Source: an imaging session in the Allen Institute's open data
# After the picture is gone: lingering cells and a resting burst in four visual areas of one mouse

Much of what the visual cortex of this mouse did about a picture, it did after the picture had left the screen. One cell in ten was quiet while its preferred picture was showing and fired in the grey interval that followed. Some of these cells kept firing when the next flash was left out, chiefly while the mouse ran, and they still carried a trace of the old picture after a different one had appeared twice. They were most common in the anteromedial area.

A second kind of late activity appeared when the mouse sat still long enough for its pupil to shrink. The usual response was weak, and a few upper cells of the cortex answered each flash with a brief volley about a third of a second after it began. Both kinds of activity carried the identity of the picture, although the mouse had no task and could earn no reward.

## The circuit and the experiment

The primary visual cortex (V1) receives the eye's signal through the thalamus and passes it to a ring of higher areas. The lateromedial area (LM) and anterolateral area (AL) adjoin it on the outer side. The anteromedial area (AM) lies toward the midline, borders the parietal cortex and is usually placed highest of the four. Excitatory cells in the upper layers carry much of the traffic between these areas.

Two-photon imaging followed 1,070 excitatory neurons, 11 times a second, in a four-month-old male head-fixed on a wheel: 382 in V1, 283 in LM, 210 in AL and 195 in AM. In each area, "upper" cells lay about 170 µm below the surface and "deeper" cells about 270 µm, roughly the upper and lower parts of layer 2/3. Each area was sampled at one spot, so areas may also differ in the part of the picture they saw. Activity is counted here in calcium events, sudden rises in the indicator GCaMP6f that probably reflect bursts more than single spikes. The median cell gave 1.5 events a minute.

The mouse had been trained to lick when a repeating picture changed, and had met these eight natural pictures in ten earlier sessions. On this day the spout was withdrawn. For an hour, pictures appeared for 0.25 s with 0.5 s of grey between them. The picture changed 354 times, and 173 flashes were left out. Grey screen came before and after, and a short film was repeated at the end.

The mouse ran for 52% of the hour, typically at 27 cm/s, with many stops. It ran no differently after a change, the event it had been trained on. After a missing flash it slowed by about 3 cm/s, so it was still sensitive to the rhythm.

## Cells take turns through the flash and the gap

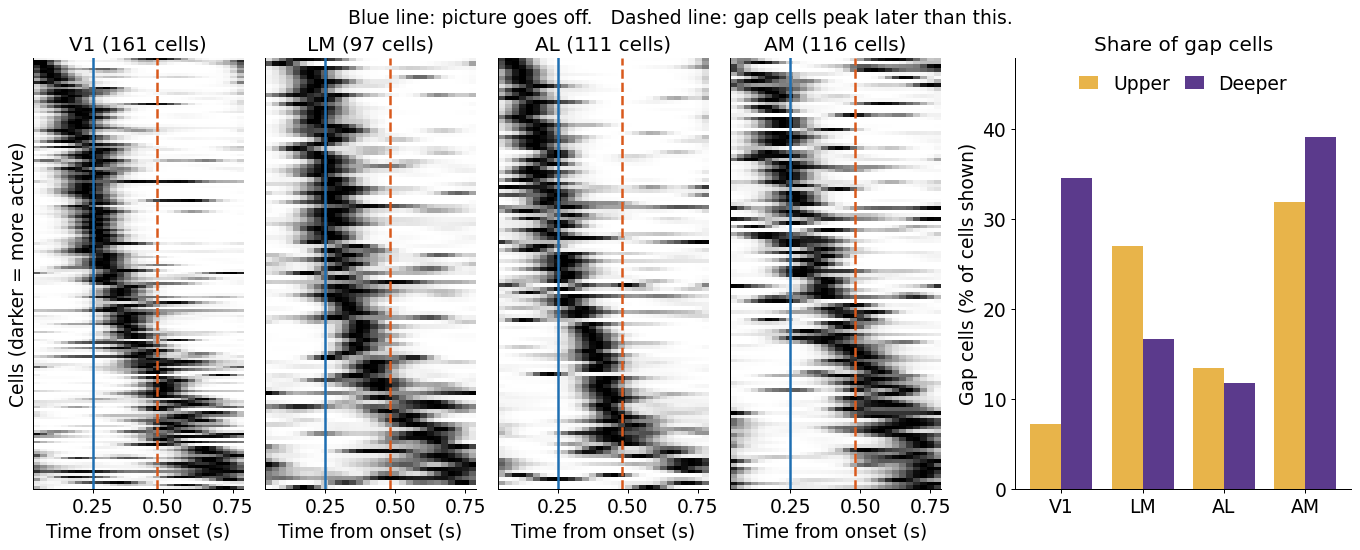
About half the cells (544) distinguished among the pictures, and 485 of these also fired at a consistent moment in the cycle. Each row of the figure is one such cell responding to its preferred picture, ordered by its timing on other trials. Together they cover the whole three-quarters of a second.

The sequence is continuous, but three labels are useful. The 265 "flash cells" peaked during or just after the picture, typically 0.23 s after onset. A middle group of 111 peaked near 0.4 s, as expected for a response to the picture's disappearance. The 109 "gap cells" peaked later than 0.48 s, typically near 0.63 s, when the screen had been grey for longer than the picture had lasted. Four cells in five kept their label between independent halves of the trials. Most were unreliable: a typical cell gave an event on only about 7% of the showings of its best picture.

Gap cells made up 36% of these tuned, timed cells in AM, against 20% in V1, 21% in LM and 13% in AL. Accordingly, AM held the picture best late in the gap. From 190 cells, the picture just shown could be identified on 37% of single trials in AM and 23–27% in the other areas, where guessing gives 12.5%. During the flash itself AL did best, at 58%, with AM at 47%.

AM's lead fits the idea that higher areas work on longer timescales, but there was no steady climb: LM was like V1, and AL was lower. Deeper V1, unlike upper V1, was nearly as rich in gap cells (35%) as AM. Late firing is therefore already present in the first cortical area. It could arise there or be fed back from above.

## Gap cells hold a fading trace of one picture

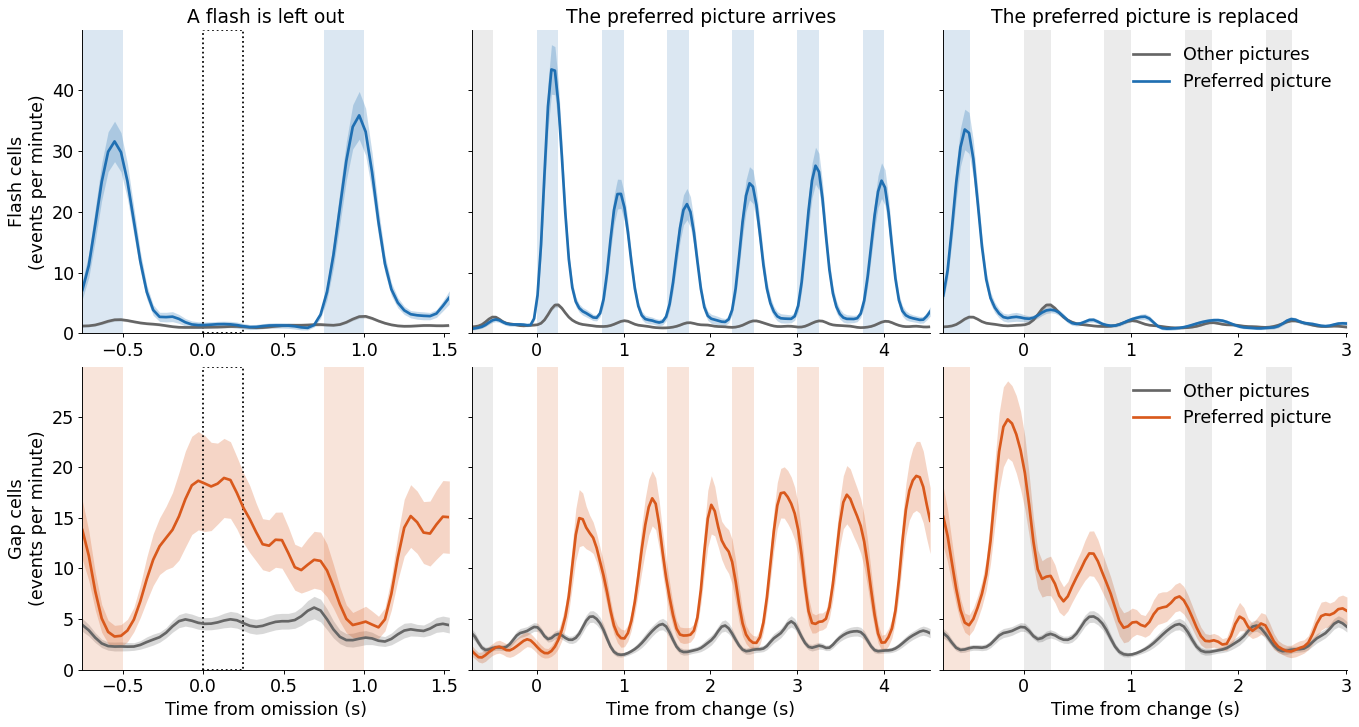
The figure follows 228 flash cells and 83 gap cells, each identified on trials other than those shown. Coloured bands mark showings of the preferred picture.

When a flash was left out, flash cells stayed at their background rate. They did not fill in the expected picture. Gap cells carried on firing, and how much depended on what had last been shown. Between 0.75 and 1.25 s after the last picture vanished, they gave 12 events a minute if it had been their preferred one and 5 if it had not. That is a ratio of 2.4 (95% interval 1.7–3.5), and among AM gap cells it was 3.9. The ten strongest gap cells, six of them in AM, supplied about 70% of the excess, and the others had a ratio of 1.8. During an omission, the whole population's gap pattern still identified the absent picture on 35% of trials.

The preferred picture has two opposite effects on these cells. It sets up their later firing, yet it suppresses them while it is present. At the moment a flash was due, they gave 18 events a minute if it was omitted and 4.5 if it appeared. Other pictures suppressed them too, so the suppression is not specific to the favourite. The late activity is more than slowly clearing calcium, since it falls with each flash and rises again on the blank screen.

The trace outlasted other pictures. After a change, cells that preferred the old picture fired at 2.2 times their usual rate in the first gap and 1.8 times in the second, by then mostly through the strongest cells. By the third gap the excess was small and uncertain. The trace thus lasted about two seconds. It also built up: the first showing of a preferred picture drew 28% fewer events than later repeats, whereas flash cells gave 50% more on the first showing.

The gap cells' persistence and build-up both survived removal of the glow from surrounding axons and dendrites, the neuropil; the flash cells' first-showing boost did not. Running speed and gaze did not differ reliably between pictures, so neither explains the selectivity. Behavioural state did matter. The ratio during omissions was 3.1 while the mouse ran and 1.3, not reliably above one, while it stood still.

A plausible mechanism is slow, picture-specific excitation masked by fast inhibition that any picture recruits. Gap cells would then fire whenever the inhibition lifts. In keeping with this, they were about two and a half times as active as flash cells on a prolonged grey screen. The slow drive might come from recurrent connections, or it might be an afterimage inherited from the retina or thalamus. This session cannot separate the two, and it does not show that the mouse used the trace.

Other work gives context. Nitzan and Buzsáki (2025) found that visual cortical firing in this task ramps through omissions, with no distinct response at the expected time. The gap cells likewise began firing before the flash was due. Hu and colleagues (2021) argued that adaptation explains memory in this task better than persistent firing does. Voitov and Mrsic-Flogel (2022) found that AM supports working memory in a different task, but also that its dominant delay activity occurred whether or not memory was needed. The passive trace seen here may be of that automatic kind.

## At rest, upper cells answer with a late volley

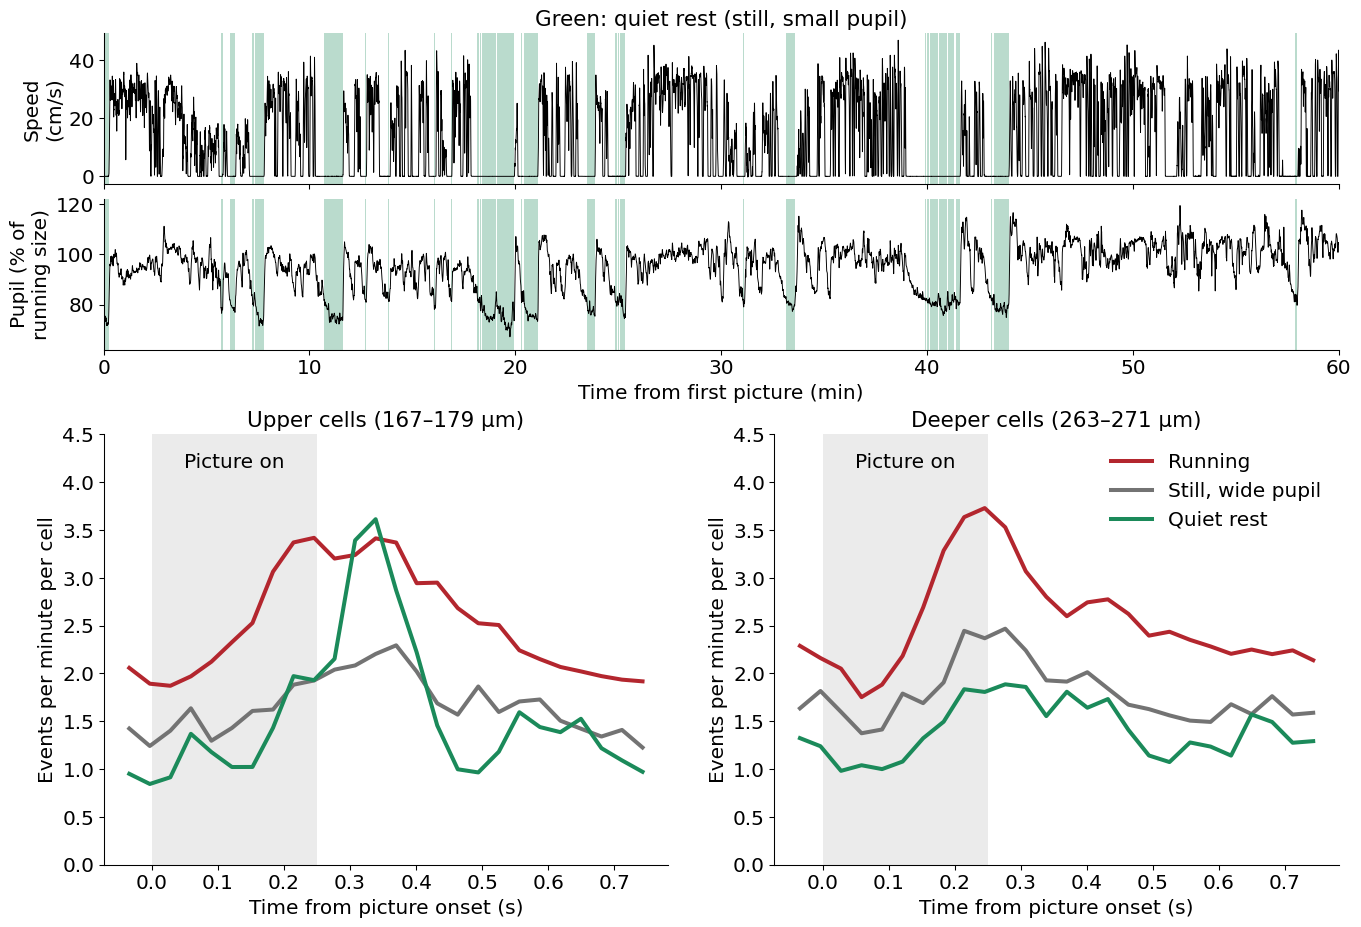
For 14% of the hour the mouse was in quiet rest, meaning the third of its still time with the smallest pupil. It had then typically been motionless for about 45 s, and its pupil had narrowed to 78% of the running diameter.

At both depths, activity during the picture fell from about 2.8 events a minute in running to 1.4 in rest, although stopping alone brought it down to about 1.8. Among deeper cells little else happened. Among upper cells a sharp peak appeared about 0.33 s after onset. It lasted little more than a tenth of a second, the limit of the imaging, and briefly matched the rate seen in running. In this window, upper cells were twice as active as during the picture itself. The corresponding factor was 1.2 in running and 1.3 when the mouse was still with a wide pupil, so stopping alone did not produce the volley. It grew after about half a minute of stillness, and was strongest in V1, LM and AL.

The volley was sparse, with only about three of the 472 upper cells contributing on a typical flash. It drew on particular cells: 10% of upper cells and 4% of deeper cells were specifically recruited in rest. Cells picked out in some rest episodes were four to eight times more active at that moment in other rest episodes than during running. About seven in ten of the rest cells were picture-selective. The resting cortex identified the picture better from the volley (75% correct) than from the flash period (63%), whereas the running cortex scored almost 90% from either.

The volley needed a picture, since it vanished on omissions. Unexpectedly, it was about 40% weaker for a changed picture than for a repeated one. It did not appear during running with a similar direction of gaze, and it remained after the neuropil signal was removed. Mice of this line occasionally have large epileptiform discharges (Steinmetz and colleagues, 2017), but the volley brightened the neuropil by only about 1%, far less than those discharges do.

One explanation is a rebound. A drowsy thalamus and cortex may answer a stimulus with inhibition, and the cells released from it would fire together. Familiar stimuli are known to evoke a rhythm near 5 Hz in mouse V1, with reduced firing at stimulus onset (Gao and colleagues, 2021). The small second hump near 0.6 s would suit such a rhythm. However, that rhythm has also been reported in alert, moving mice. Because every picture lasted 0.25 s, the volley could equally be a response to the picture's disappearance that rest brings to the fore.

## Deeper cells favour a change

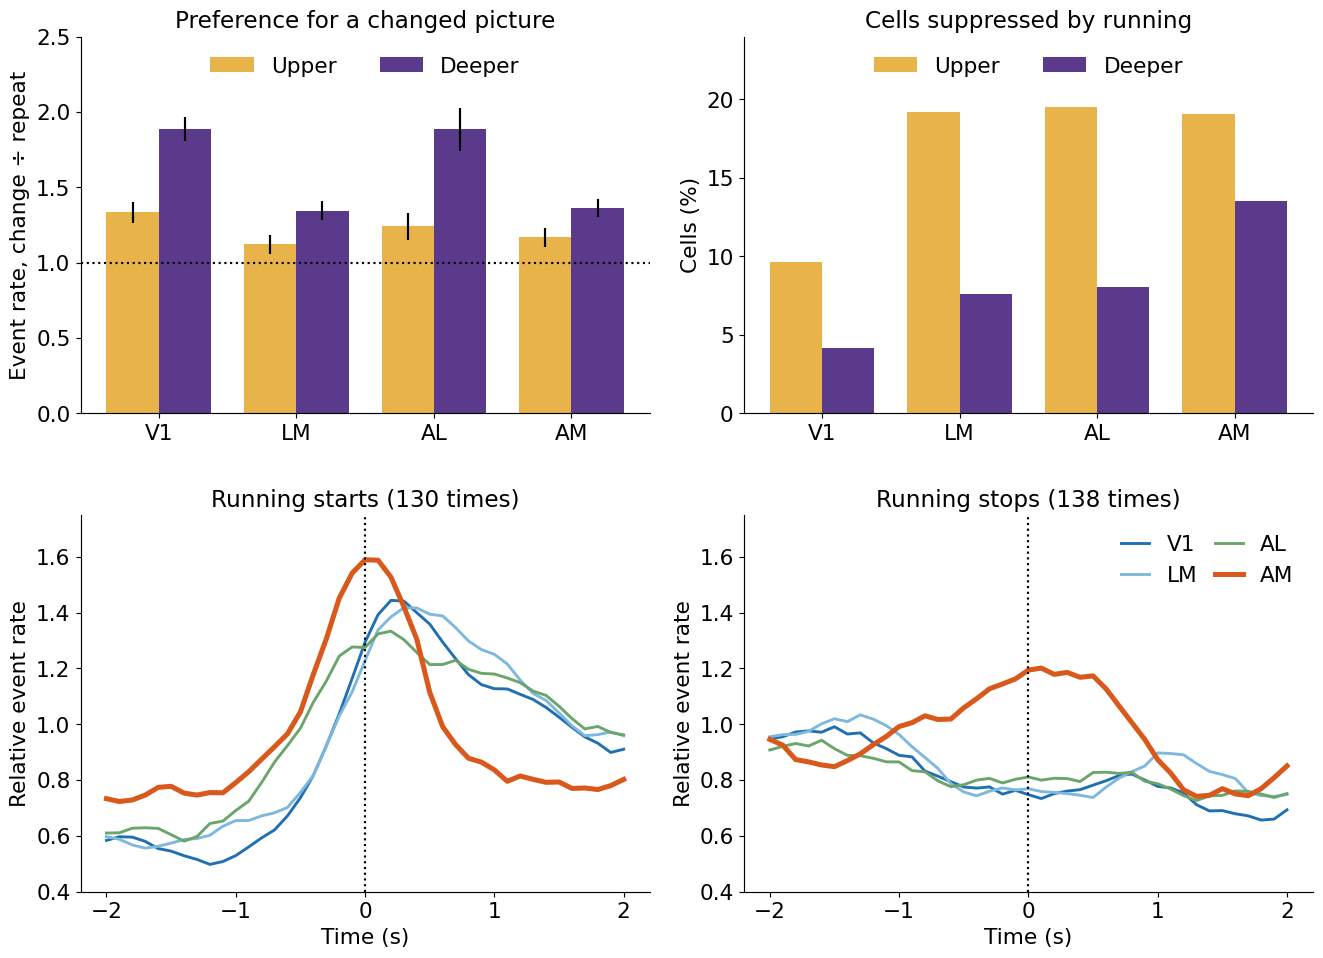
A changed picture usually drives visual cortex harder than a repeated one. In this mouse that preference belonged mostly to the deeper cells (top left). They gave 1.6 times as many events for a change as for the fifth to tenth showing of the same picture, compared with 1.2 times for upper cells. The order was the same in all four areas, in both running and stillness. Deeper V1 and deeper AL were highest, each at 1.9. There was no growth from V1 to AM.

The depth order is firmer than the size of the effect. In fluorescence strictly cleared of neuropil, deeper cells still favoured changes, though not reliably in LM, but the preference disappeared in upper cells and in flash cells taken as a group. Event counts therefore probably overstate it.

Synapses that weaken with repeated use are the usual explanation for such a preference. One guess is that deeper cells, lying closer to the input layer, reflect that weakening more directly, while local recurrent excitation steadies the upper cells. Because the mouse had no spout to lick and kept its speed at a change, the difference is unlikely to be a motor signal.

## Running favours some cells and suppresses others

Running raised the overall event rate 1.7-fold, but individual cells went different ways. It enhanced 29% of cells, typically almost fourfold, and suppressed 11%, typically to about a third of their still rate. Suppressed cells were twice as common in the upper tier as in the deeper one, 16% against 8%, with the same direction in every area (top right). More than half of the cells recruited in quiet rest belonged to this suppressed group.

These were stable traits. Among the more active cells, running effects correlated at 0.82 between the two halves of the hour, and at 0.55 between pictures and grey screen. Running also shifted the brain a few micrometres, widened the pupil and altered gaze. Allowing for either sideways motion or the eye, 85–91% of the affected cells kept their direction of effect, but only about four in ten remained clearly tied to running. The larger calcium events followed the same pattern, which argues against a motion artefact; arousal is harder to exclude.

Behavioural state thus changes which cells represent a picture as well as how strongly they fire. The whole population identified the picture on 96% of running trials and 80% of resting trials. A readout fitted to the running cortex managed only 60% in rest, or 66% when gaze was roughly matched. Running is known to recruit several classes of inhibitory neuron, including those that inhibit other inhibitory cells (Pakan and colleagues, 2016). Different mixtures of these inputs could push neighbouring excitatory cells in opposite directions.

## AM also marks the moment of stopping

All four areas roughly doubled their activity as the mouse set off (bottom left of the figure above). They parted when it stopped (bottom right). Activity fell by 8–20% in V1, LM and AL but rose by 21% in AM. Deeper AM rose by about 30%, spread over many cells, whereas the rise in upper AM came from a single cell that fired at six stops in ten. Depending on how a stop is timed, 7–12% of AM cells were specifically active around it, against 2–3% elsewhere. Only one or two of the AM stop cells also marked starts.

Nothing on the screen depended on the wheel, so a stop brought no change in the pictures. The contrast between areas persisted for the 60 stops with no rapid eye movement nearby. It was smaller in neuropil-cleared fluorescence, where only deeper AM rose reliably, which makes this the most tentative finding. Given AM's position beside parietal cortex, a signal about braking or posture is a reasonable guess.

## Neighbouring cells share little

Neighbouring cells did not prefer the same pictures. Tuned cells 20–50 µm apart shared a favourite 14% of the time and cells over 200 µm apart 13%, both close to chance. Cells lying roughly above one another were hardly more alike.

Trial-to-trial fluctuations, beyond those due to picture, running and pupil, were only weakly shared. Their correlation was 0.013 at 20–50 µm, 0.007 beyond 200 µm and 0.005 between areas. Having the same favourite picture roughly doubled the correlation, both within a site (0.014 against 0.007) and between areas (0.008 against 0.004). That advantage came almost entirely from showings of the shared favourite. On a prolonged grey screen, like-tuned and unlike pairs were equally correlated, at 0.008 within a site and 0.005 between areas, while near neighbours kept their twofold lead. Like-tuned cells therefore probably just share the ups and downs of a common visual drive, with little sign of standing groups linked across areas.

## Few cells respond to nothing

Counting either selectivity or locking to the flash rhythm, 76% of cells responded to the pictures. The film reliably drove 46%, including 102 cells that the pictures had missed. That left 158 cells, or 15%, with no detectable response to anything shown.

These cells were alive and gave clear calcium events, at about half the rate of the rest, and a fifth of them were modulated by running. They made up 40% of the least active quarter of the population and only 1% of the most active quarter. There is thus little sign here of a busy, non-visual class of excitatory cell. Most were probably too quiet to judge, or tuned to something that eight pictures and one film did not contain. Cells that never fired would not have been seen at all, so the truly silent share is unknown.

